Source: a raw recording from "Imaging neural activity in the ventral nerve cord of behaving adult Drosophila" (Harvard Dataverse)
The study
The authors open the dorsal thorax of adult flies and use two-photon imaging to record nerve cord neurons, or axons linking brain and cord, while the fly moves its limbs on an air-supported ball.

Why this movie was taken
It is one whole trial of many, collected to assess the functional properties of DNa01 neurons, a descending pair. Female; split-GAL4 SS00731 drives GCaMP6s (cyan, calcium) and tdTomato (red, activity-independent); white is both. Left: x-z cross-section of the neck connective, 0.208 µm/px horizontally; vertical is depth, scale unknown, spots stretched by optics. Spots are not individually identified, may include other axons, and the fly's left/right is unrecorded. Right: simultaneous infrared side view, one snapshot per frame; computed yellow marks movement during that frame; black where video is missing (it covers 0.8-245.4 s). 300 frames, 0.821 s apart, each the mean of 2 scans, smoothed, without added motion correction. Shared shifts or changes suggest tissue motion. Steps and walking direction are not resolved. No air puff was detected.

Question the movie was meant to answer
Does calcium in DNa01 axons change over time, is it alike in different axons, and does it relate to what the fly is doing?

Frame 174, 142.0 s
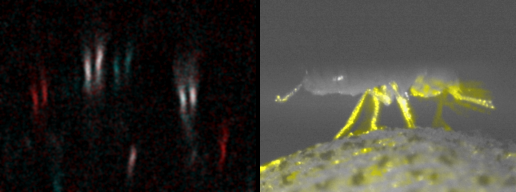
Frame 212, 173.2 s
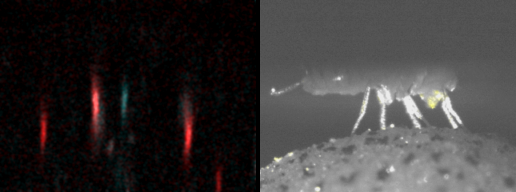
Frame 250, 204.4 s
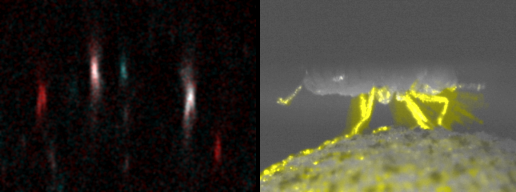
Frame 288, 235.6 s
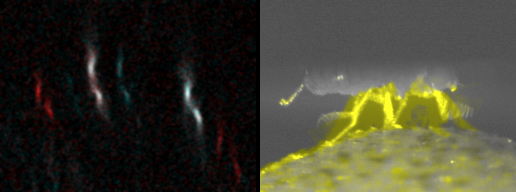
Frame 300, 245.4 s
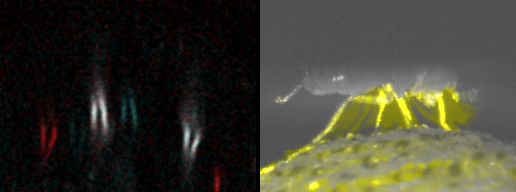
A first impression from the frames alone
One presumed DNa01 axon gains calcium alone for well over ten seconds before the resting fly moves. Seen: from about 180 s this axon's GCaMP6s relative to tdTomato climbs to about two and a half times its 173.2 s value by 197.0 s. The partner stays at its floor, the outer pair stays tdTomato-only, the legs are planted and the ball is still. By 196.2 s the axon is pale while the partner is still tdTomato-rich. Only after the brief movement at 197.8 s does the partner rise. Known: GCaMP6s lag would delay a rise, not advance it, so some calcium precedes the visible movement. Inference: a one-sided drive may build below the threshold for walking, as a latent steering bias or a slow state change. The rise may also be unrelated to the next bout, because this is a single event and the starts at 46.8, 99.3 and 110.8 s lack it.

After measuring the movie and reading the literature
One presumed steering axon brightens before movement
Once, in one fly standing almost still for 54 seconds, calcium in one of two presumed walking-related nerve fibres roughly doubled over the last 15-17 seconds before the fly moved while the other stayed flat, but the legs and ball were creeping very slightly at the time, and none of 16 shorter rests showed such a rise.

Limits first: this is one event, 1 of 17 scored rests, in one of two flies. No other rest exceeds 8.2 s, so repetition in long rests cannot be tested; the side of the next turn cannot be read; and a test for calcium leading posture did not support a lead.

DNa01 is a left-right pair of brain-to-nerve-cord neurons linked to walking and, one side at a time, to turning. Here, after walking stops at about 142 s, both presumed DNa01 axons decay. One (A) settles at a calcium ratio of 0.34 and stays flat for over 20 s. It then climbs to about 0.40 at 180-190 s and to 0.68 at 197.0 s, one frame before large leg movement. Its partner (B) stays at 0.26 and rises only after movement starts. A's red signal, an outer red profile and empty tissue do not change. Onset is 172-190 s depending on the fit, most simply 181 s; size is 2.0-fold (2.4 in the brightest pixels).

Could processing have made it? Each frame averages two scans, but neighbouring frames carry independent noise and none is repeated, so later activity did not leak backwards. An unknown display black level could inflate the fold, yet assumed offsets leave at least 1.64-fold. Registration is rigid and many frames are doubled by motion, but the partner, treated identically, is flat.

The fly was not perfectly still. Sub-pixel tracking shows slow settling throughout, faster ball creep from about 179 s, a middle-leg change near 188-190 s, and ball and hindleg creep at 2-3 times the resting level in the last 3 s. A's level follows hindleg position (r=-0.85; B -0.01), but slow drifts correlate easily. Against posture as a sufficient cause, similar creep at 151-157 s went with a flat A, and before 190 s short-term changes correlate weakly. A faint GCaMP-only neighbour also dims in the last seconds; similar low frames occur elsewhere.

What is seen: a real, one-sided rise in a nearly still fly, with small posture changes. What is untested: the axon's identity and side, which of calcium and posture drives the other, and any link to the later movement. In 16 shorter rests neither axon rose by more than 8%, a weak negative because they were short.

The source text does not describe this and says timing could not be established; figures were not viewable. Nearest known is DNa02, with a 250 ms lead and steering signals in stopped flies. Pre-walking rises and locust preparatory activity are also known. What remains new is the length and one-sidedness in a presumed DNa01 axon, once.

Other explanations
1. Rise unrelated to the later movement, a slow spontaneous fluctuation (about 20%). FOR: one event; 16 of 16 other rests lack it. AGAINST: A is flat for over 20 s before and steepens right up to movement. The other rests are 3-8 s and test this weakly.
2. Purely latent drive with no motor expression, building to a threshold (about 12%). FOR: the early part (180-190 s) is only weakly tied to posture changes. AGAINST: ball creep is already faster at 179-187 s, the steep part has clear creep, and no calcium lead is established.
3. Focus drift, background, display processing or neighbour spill-over (about 6%). FOR: the tissue shifts from frame to frame, the weak neighbour dims, and the display black level is unknown. AGAINST: flat red and partner; the neighbour loses about 25 units while A gains about 75 and they stay separate; the rise survives assumed offsets (1.64 times or more) and position matching before 190 s.
4. A is not DNa01 but another, e.g. ascending or postural, axon (about 2% as a full account; the labelling itself is not excluded). FOR: spots are not identified. AGAINST: it tracks B at r=0.86 over the trial and follows walking.

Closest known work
PMC12279373 (opened): nearest. DNa02 firing rises about 250 ms before walking starts; lateralised odour still changes DNa02 firing in stopped flies ('latent steering drives'); undetected posture changes conceded. Same: one-sided steering-cell activity without overt walking. Differs: immobile data are from DNa02 and stimulus-evoked, with a sub-second lead. Left as new: one spontaneous rise over 15-17 s in one presumed DNa01 axon with the partner flat and measurable creep (1 of 17 rests).
PMC12778575 (opened): calcium imaging of DNa01 and others; left-right differences go with steering; no rest ramp in the passages read.
PMC6197219 (source): side-specific DNa01 activity; cannot settle whether it precedes behaviour.
PMC9605690 (opened): descending populations; most encode walking, a few resting, with a postural role suggested for those.
PMC10168698 (opened): some brain regions rise hundreds of ms before spontaneous walking; undetected preparatory movements raised as a cause.
PMC10495430 (opened): slight average rise in residual brain activity before running.
PMC7047666 (opened): review; locust descending neurons elevated during and after a preparatory phase of walking.
PMC8260785 (not opened; abstract): multi-second pre-saccade ramps in larval zebrafish hindbrain.

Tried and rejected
Tissue motion or focus as the main cause: not supported (flat red, flat partner; position matching holds before 190 s, only 2 matched frames after). Neighbour spill-over: rejected, the neighbour dims and stays separate. Creep as a sufficient cause: not supported, similar creep at 151-157 s with flat A. Proboscis activity as driver: mouth-region tint is lower, not higher, during the ramp (4.9 vs 7.2). Temporal smearing: rejected, flat-rest lag-1 autocorrelation -0.08 (A) and -0.21 (B), pixel-noise frame correlation 0.01, no duplicated frames. My first draft's claim that calcium began before any clear increase in creep is withdrawn, as is the claim that the weak profile reached its trial minimum: true only of a smoothed trace (17.9 vs 20.7 at 14 s), while single frames go lower elsewhere. First posture script failed, replaced by a check. Turn direction was not attempted.

